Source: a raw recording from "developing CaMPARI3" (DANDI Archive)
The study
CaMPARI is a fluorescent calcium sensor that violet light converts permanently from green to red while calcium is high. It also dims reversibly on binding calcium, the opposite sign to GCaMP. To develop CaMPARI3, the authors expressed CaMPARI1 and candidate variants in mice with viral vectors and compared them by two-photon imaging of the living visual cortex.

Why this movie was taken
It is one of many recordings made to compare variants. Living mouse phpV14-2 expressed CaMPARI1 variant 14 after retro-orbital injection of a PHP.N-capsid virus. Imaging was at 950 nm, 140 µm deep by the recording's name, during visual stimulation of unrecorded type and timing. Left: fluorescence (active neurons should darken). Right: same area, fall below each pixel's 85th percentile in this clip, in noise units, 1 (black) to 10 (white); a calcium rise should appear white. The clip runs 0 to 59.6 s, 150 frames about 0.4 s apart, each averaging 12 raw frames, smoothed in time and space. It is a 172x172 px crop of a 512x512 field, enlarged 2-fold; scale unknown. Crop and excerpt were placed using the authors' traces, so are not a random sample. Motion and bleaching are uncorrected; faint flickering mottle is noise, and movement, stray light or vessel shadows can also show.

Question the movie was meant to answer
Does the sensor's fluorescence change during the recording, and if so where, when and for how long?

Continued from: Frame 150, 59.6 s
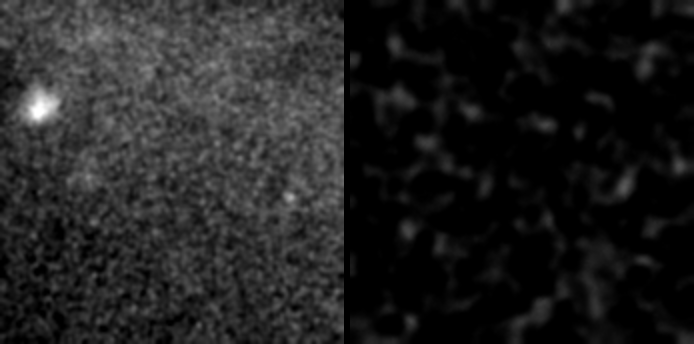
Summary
Visual-cortex neurons here express CaMPARI1 variant 14. When a neuron fires, calcium enters, binds calmodulin in the sensor and dims it; pumps and exchangers then remove calcium and fluorescence returns. No violet light is described, so only this reversible dimming is considered.

One bright object, probably a strongly expressing soma, stayed within about 10% of its usual brightness until about 27 s. It then dimmed locally, losing most of the eventual quarter of its fluorescence within about 0.8 s. It was deepest at 28.4 to 28.8 s, stayed 10 to 16% low until about 32.4 s and neared its usual level by 33.6 s, consistent with a spike train and slow clearance. Smaller dips followed: about 10% near 34.5 and 42.6 s, about 16% near 47 s, and a long one from 50.8 s that reached about 20% at 55.6 s and had not fully recovered at the end.

The neuropil went through repeated shallow, shared dimmings, near 9.6, 18, 22, 25.6, 31, 37.6, 41 to 42, 46, 51, 54 and 56 s, mostly lasting 1 to 3 s. These fit weak synaptic drive, slight brain movement or a common change in light. The drop map still almost emptied at 58.0 s, so bleaching of the tissue was not substantial.

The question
Partly answered. Fluorescence changes reversibly. The clearest change is local to the bright soma, from about 27 to 33 s: it starts at about 27 s, covers nearly the whole soma at 28.4 s and is nearly gone by 33.6 s. Two weaker candidates follow. One, about 45 to 49.6 s, grows out of a shared dimming but outlasts it. The other starts at 50.8 s, is deepest at 55.6 s and is still about 10% low when the clip ends; it overlaps shared dimmings and its strongest part moves within the soma, yet it persists at 57.2 s after the neuropil recovers. Neuropil dips are brief and widespread, and larger where the tissue is brighter.

The movie cannot establish that calcium caused any of these. Sideways movement is too small to explain the cell's dips, but focal movement is uncorrected and stimulus timing unrecorded. One cell in a selected clip also says little about the variant's general performance.

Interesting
1. The neuropil dims together and recovers within seconds, repeatedly, by an amount that follows local brightness. This could be synchronous synaptic input, blood absorbing more light as vessels dilate, or axial movement, which can reach several microns in awake mice (PMC7318612). I am fairly sure the dips recur, unsure why. Motion registration plus a calcium-insensitive second fluorophore would separate these; aligning dips with stimuli would test visual drive.

2. The soma's first dip began abruptly, deepened slowly for about a second, then left a weak tail of several seconds. Sustained firing and slow calcium release by the sensor, known for CaMPARI1 (PMC6202339), could shape this, and a second small burst could lengthen the tail. Confidence is moderate, because the tail persists after the shared dimming at 30.8 s ends. Simultaneous cell-attached recording, analysed without smoothing, would relate spikes to dimming.

3. From 50.8 s the soma stayed dim for most of the last 9 s, while the strongest part of the dip moved from one edge to the core. Prolonged firing could hold the sensor dim, and uneven calcium or sensor excluded from the nucleus could localise it, but a slow focal shift is a serious alternative. Fast volumetric imaging with a nuclear marker would test this, and would also confirm that the bright object is a living neuron.

